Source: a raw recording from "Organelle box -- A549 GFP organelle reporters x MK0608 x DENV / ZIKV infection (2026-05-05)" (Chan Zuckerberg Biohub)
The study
Live A549 human lung adenocarcinoma cells carry one GFP organelle marker and one mCherry virus reporter. Wells combine the antiviral MK-0608, which blocks viral genome replication, or DMSO vehicle with no infection, dengue (DENV) or Zika virus, and are imaged in 3D on a spinning-disk confocal.

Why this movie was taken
It is one of 16 fields of well D3, an uninfected control with 30 µM MK-0608; well D2 is the matching DMSO control. Nobody chose it for what it shows. Top left: GFP-G3BP1, a stress granule marker. Top right: label-free phase, one plane. Bottom left: mCherry pAL40, the DENV infection sensor; from general knowledge, such sensors are anchored in the endoplasmic reticulum and enter the nucleus once cut by viral protease. Bottom right: merge, GFP green, mCherry magenta. Four frames, 0, 6, 12 and 18 h after the first; 0.353 µm per pixel. GFP is a maximum projection that may not span the cells' whole depth. Gamma is 0.7, contrast is fixed, and the brightest parts can saturate. Bleaching, drift and focus are uncorrected; cells can move, divide or detach unseen between frames.

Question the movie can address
Without virus but with the drug, how do G3BP1, the sensor and the cells look over 18 h, and does anything change?

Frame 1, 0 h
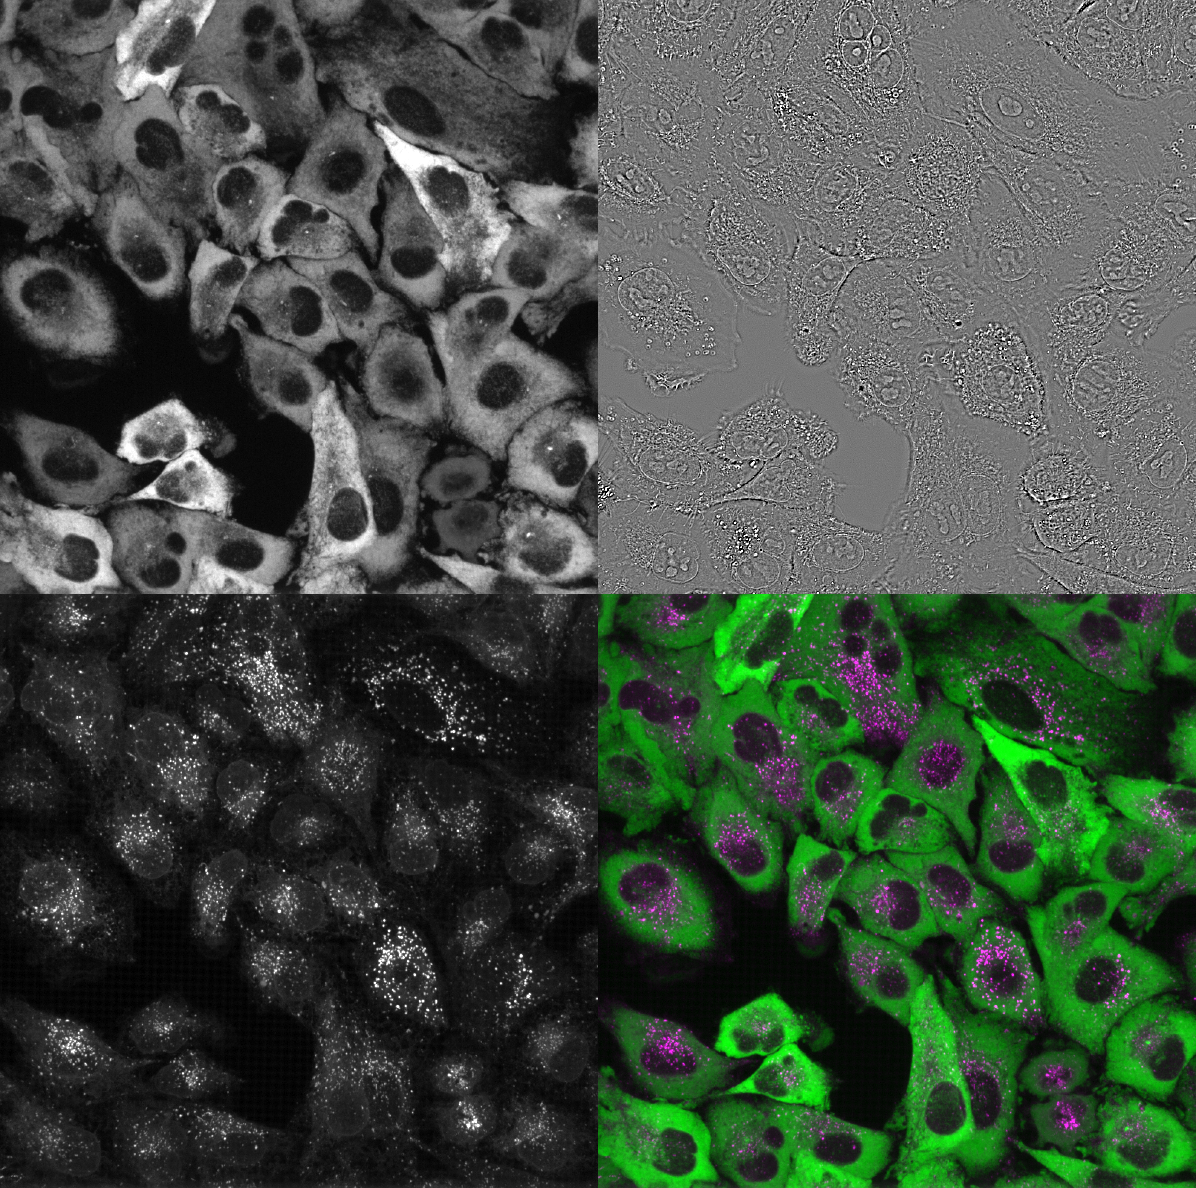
These A549 lung carcinoma cells hold G3BP1 in its resting, dispersed state. G3BP1 is a cytosolic RNA-binding protein. When stress stalls translation initiation, it binds the released mRNA and condenses with it into stress granules. Here GFP-G3BP1 fills the cytoplasm smoothly and leaves the nuclei dark. A few cells carry one or a few small bright foci, but none has the many granules of a full stress response. Brightness differs strongly between neighbours, probably through unequal expression.

The pAL40 sensor is brightest in perinuclear puncta, not in nuclei. The puncta are possibly sensor or mCherry accumulating in lysosomes, where mCherry stays fluorescent (PMC3931630), though no lysosomal marker tests this. Most nuclei still hold a faint, even mCherry haze, at least as bright as the dim cytoplasm between puncta, and some have a brighter rim, as expected for an ER-anchored protein continuous with the nuclear envelope. Without virus, the haze probably comes from ER above and below the nucleus or a little freed mCherry. It is this sensor's baseline, not a sign of infection.

The cells are mostly spread and adherent, bordering an open gap. Several have lobed or multiple nuclei, which one frame cannot attribute to the drug. Two small, dim cells with poorly excluded nuclei may be new daughters or failing cells.

MK-0608, a nucleoside analogue, targets the viral polymerase, which is absent here. The field therefore tests whether the drug leaves host cells undisturbed, although a drug effect would require comparison with DMSO.

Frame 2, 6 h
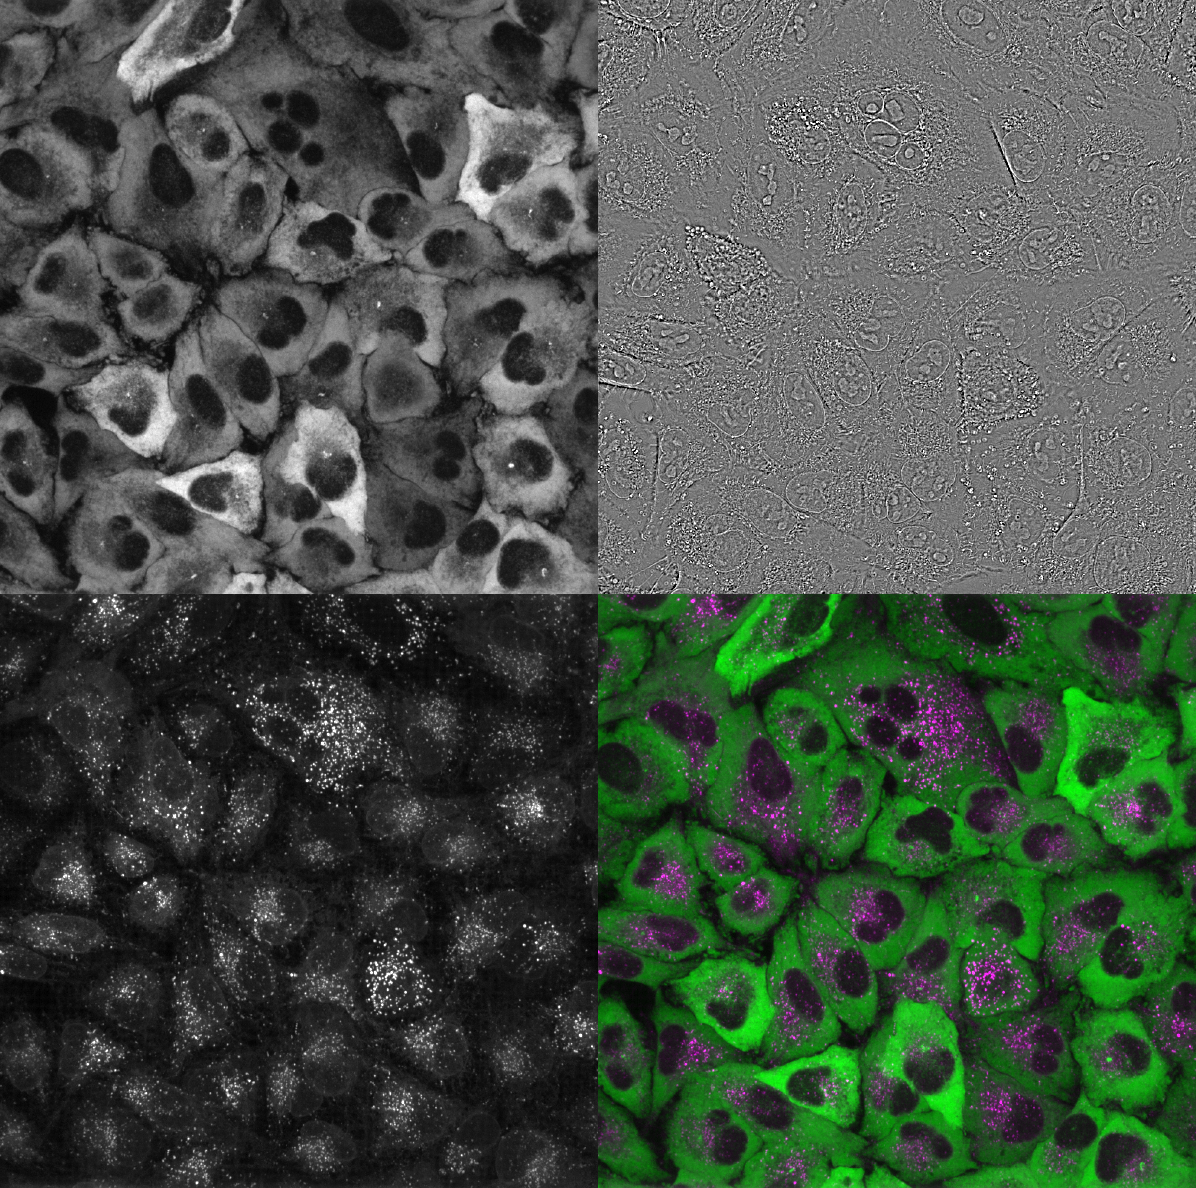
The cells have closed the gap, and the field is now nearly confluent. Neighbours moved in different directions while the cell with the coarsest sensor puncta barely shifted, so this is migration and spreading, not stage drift alone. A549 cells are motile, and free edges probably drew them in. Growth may also contribute: where the two small, dim cells lay, two dim, spread cells now have well-excluded nuclei. If they are the same pair, they were probably new daughters rather than failing cells. Another small, touching pair may be recent daughters, though no division was caught.

G3BP1 remains dispersed. More cells seem to carry one or a few foci, often beside the nucleus, but none shows widespread granules; these foci may be small condensates or aggregates.

The sensor's puncta persist, and the faint nuclear haze is no stronger relative to the cytoplasm than before, consistent with no viral protease. A cell with several nuclei, apparently the same one as before, has moved roughly 27 µm, keeps its four nuclei and remains spread, so that state is compatible with survival and migration over 6 h.

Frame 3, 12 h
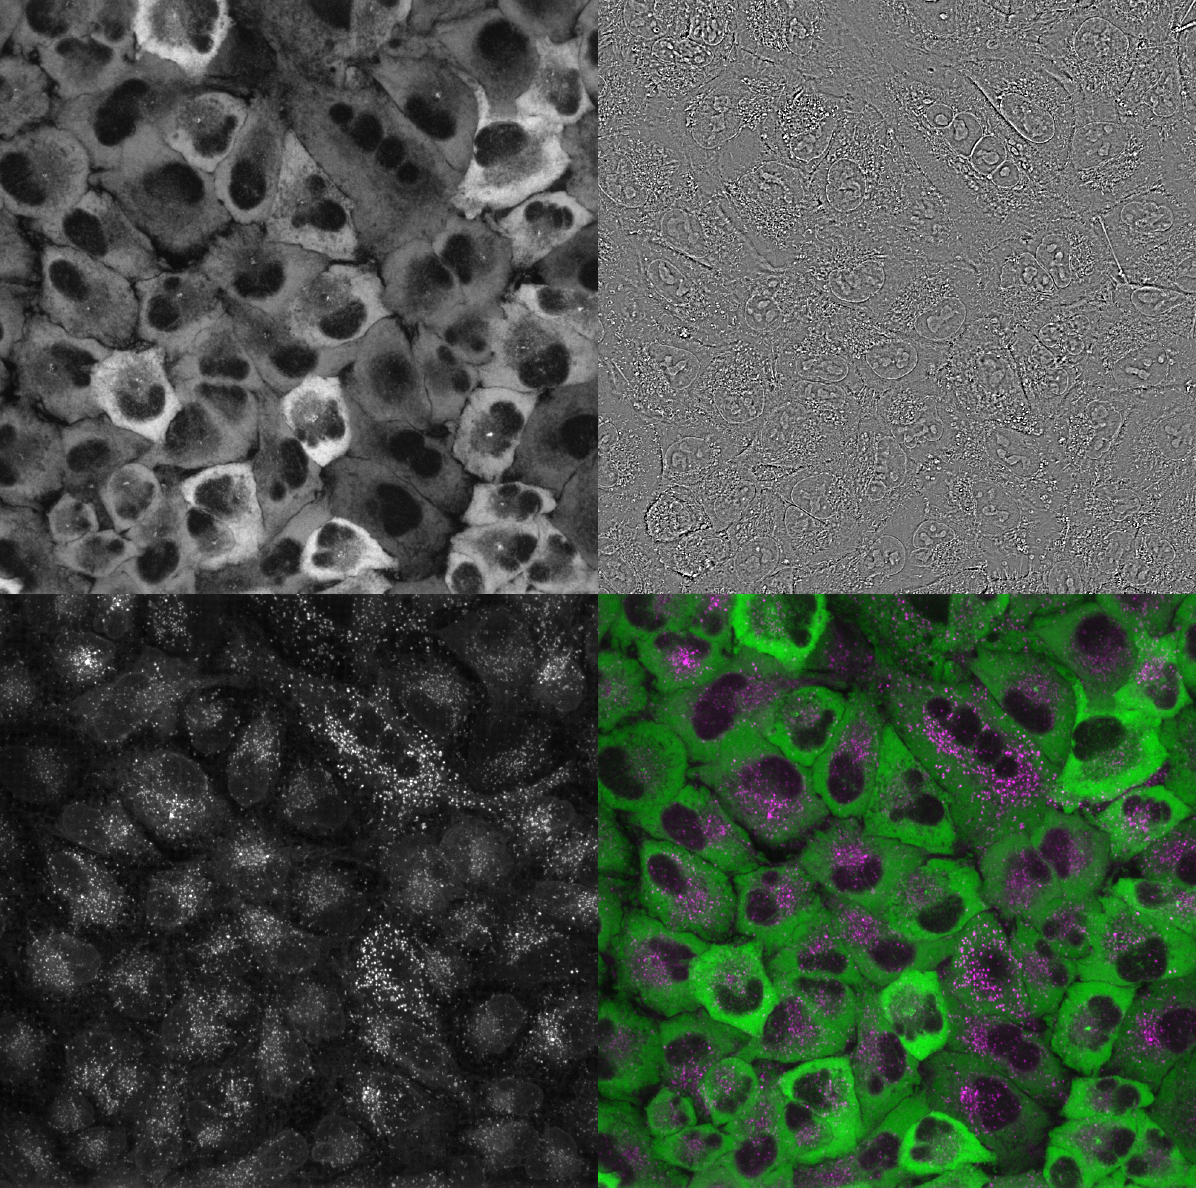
The monolayer is packing more tightly: about 64 cells can be counted, against about 53 at 6 h in a field that was already nearly full, with only slivers of open space left. Division probably contributes, alongside cells moving in. Near the centre, two similar cells lie against each other with flattened nuclei mirrored across their shared border, as recent daughters would, although no mitosis was caught.

Crowded cells still rearrange. The apparently same multinucleated cell has become elongated, and its four nuclei, previously clustered, now form a row. It has survived 12 h without visibly dividing; its neighbours probably constrain its shape.

G3BP1 stays dispersed, so there is still no sign of a broad stress granule response. What seems to be the same bright cell near one edge keeps its single large focus, about 1.5 µm across, which fits a stable aggregate or body better than a brief stress granule.

The sensor's perinuclear puncta persist and its nuclear haze stays faint. Lobed nuclei remain common, but DMSO-treated cells of this experiment have them too, so the drug is not needed to produce them; whether it adds to them would take a count.

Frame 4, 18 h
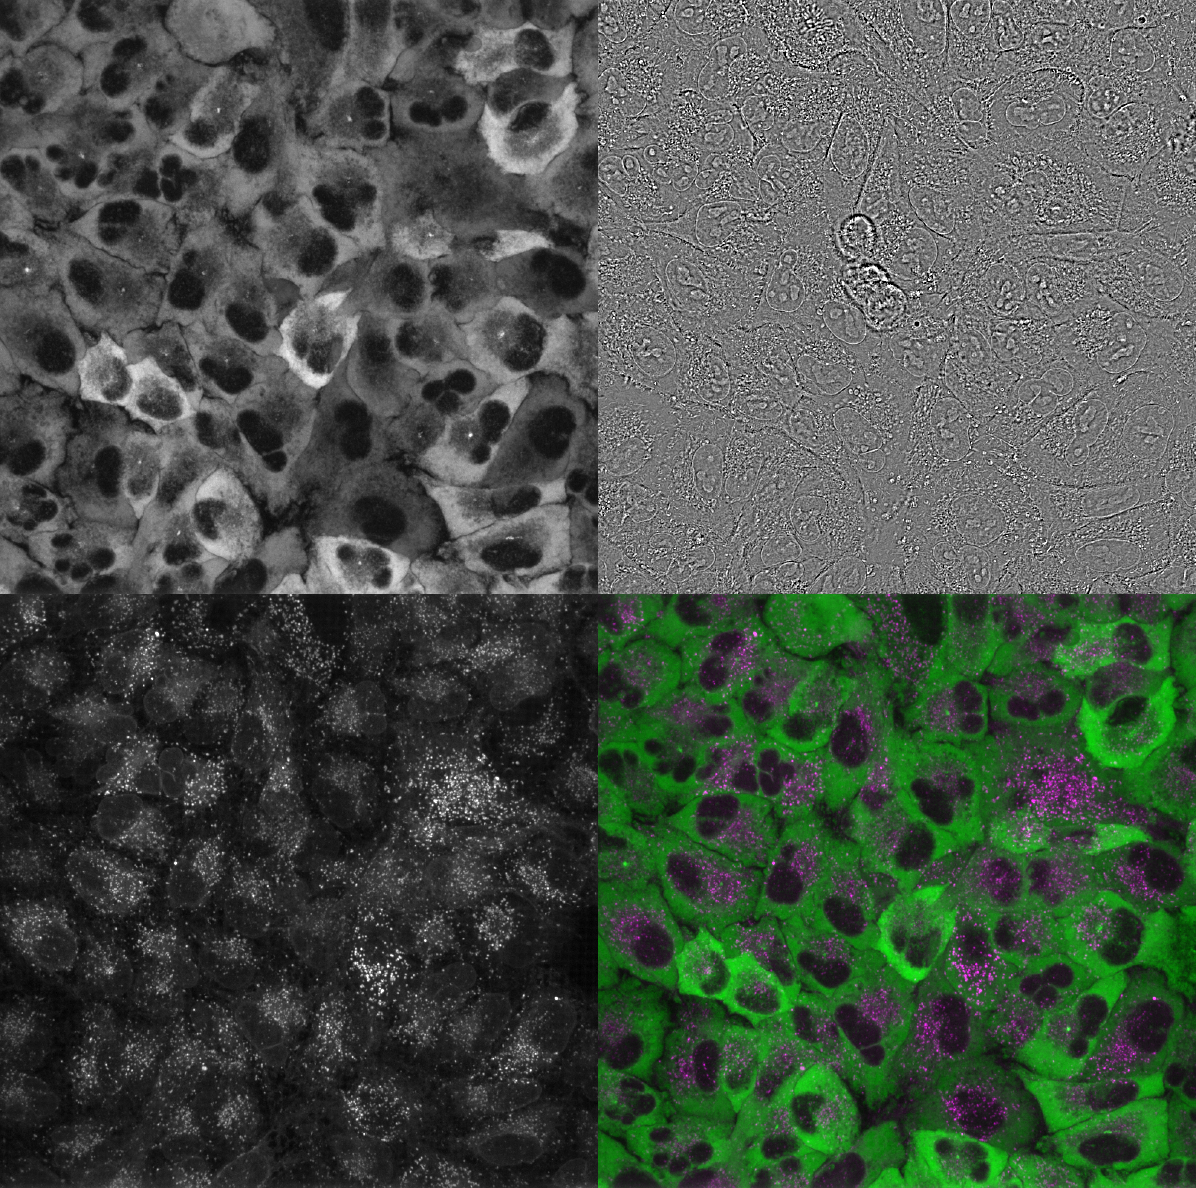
The drug-treated cells still enter mitosis in the crowded layer. One oval cell has G3BP1 spread evenly where a nucleus should exclude it. Phase shows a cluster of short rods inside it, and sensor puncta are cleared from a patch at the same place, so its chromosomes have probably condensed after the nuclear envelope opened, around prometaphase or metaphase. Where one bright cell lay, two smaller, equally bright cells now touch, as daughters sharing its G3BP1 would, though that division was not caught. About 75 cells can now be counted.

New rounded, granular bodies appear in phase near the centre with no matching round GFP cells. They are probably dead cells or debris lying on the layer, but their origin is unseen, and the surrounding cells stay spread. Similar bodies lie on DMSO-treated cells at this time, so they need not reflect the drug.

G3BP1 remains dispersed. The apparently same bright cell has changed shape but keeps its large focus, further supporting a stable body. The sensor's coarse puncta persist and its nuclear haze is no stronger. The four-nucleus row can no longer be seen, but a large, dim cell nearby with very dense, coarse sensor puncta is probably the same cell, its nuclei obscured.

Over 18 h the drug-treated layer thus shows neither broad stress granule assembly nor evident sensor activation.

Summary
G3BP1 is a cytosolic RNA-binding protein that condenses with stalled mRNA into stress granules. The pAL40 sensor should stay on the endoplasmic reticulum until viral protease releases it. At 0 h, GFP-G3BP1 was dispersed in the cytoplasm, the sensor was brightest in perinuclear puncta with only a faint haze in most nuclei, and the cells bordered an open gap. By 6 h they had closed it, probably mainly by migrating and spreading, as neighbours moved in different directions. Visible cells rose from about 45 at 0 h to 53, 64 and 75 at 6, 12 and 18 h, probably helped by division. A cell with four nuclei, apparently the same one up to 12 h, migrated and elongated with its nuclei in a row; at 18 h only its coarse sensor puncta probably identify it. By 18 h two bright cells touched where one had been, as daughters would, another cell was very probably in mitosis, and rounded bodies, probably dead cells or debris, lay near the centre. Throughout, G3BP1 formed only isolated foci, and the sensor showed no rise in nuclear signal.

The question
The movie answers this partly. All four frames show dispersed G3BP1 without widespread granules, and a nuclear sensor haze that does not strengthen, so neither reporter shows an evident response to the drug without virus at these times. Granules that formed and dissolved within a 6 h gap would be missed. The cells did change: they closed the gap by 6 h, became crowded by 12 h and kept rearranging to 18 h, with one probably in mitosis, so the drug did not stop movement or entry into mitosis. DMSO fields from well D2 look alike: dispersed G3BP1 with few foci, faint nuclear haze, gaps filling with more cells, lobed nuclei and, in one field, similar rounded bodies at 18 h. None of these therefore requires the drug. With one well of each, a modest effect on growth or nuclei cannot be excluded. In a related ER-anchored reporter, dengue raised nuclear signal from about 8 h after infection while uninfected cells showed no increase (PMC9640912). Without an infected well, this movie cannot show that its own sensor works.

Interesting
1. Lobed and multiple nuclei occur in every frame. They could reflect failed division, A549 genome instability or crowding; DMSO cells have them too, so the drug is not required. Their presence is clear; a crude measure of nuclear outline found no steady increase over time. Nuclear and membrane labels, imaged every few minutes and counted in drug and DMSO wells, would test the cause and any smaller drug effect.

2. One cell, apparently the same at every time, keeps a single large G3BP1 focus, about 1.2 to 1.5 µm across. A stable aggregate or other body fits better than a transient granule. I am moderately confident of its identity and persistence, though it could dissolve and re-form unseen. Photobleaching recovery, staining for poly(A) RNA and other granule proteins, and cycloheximide, which dissolves typical stress granules, would help.

3. Sensor signal differs greatly between cells. One cell, probably the same, stays coarsely punctate near one place for 18 h, and the four-nucleus cell is coarsely punctate too. Lysosomal accumulation of mCherry, which stays fluorescent there (PMC3931630), is plausible but untested. The faint nuclear haze could be ER above and below the nucleus or mCherry freed without virus; mCherry has been found in nuclei of uninfected HeLa cells (PMC13399571). The differences are clear; their causes are guesses. LysoTracker or LAMP1 labelling, blocking autophagy, single confocal planes and a protease-resistant sensor would test them.

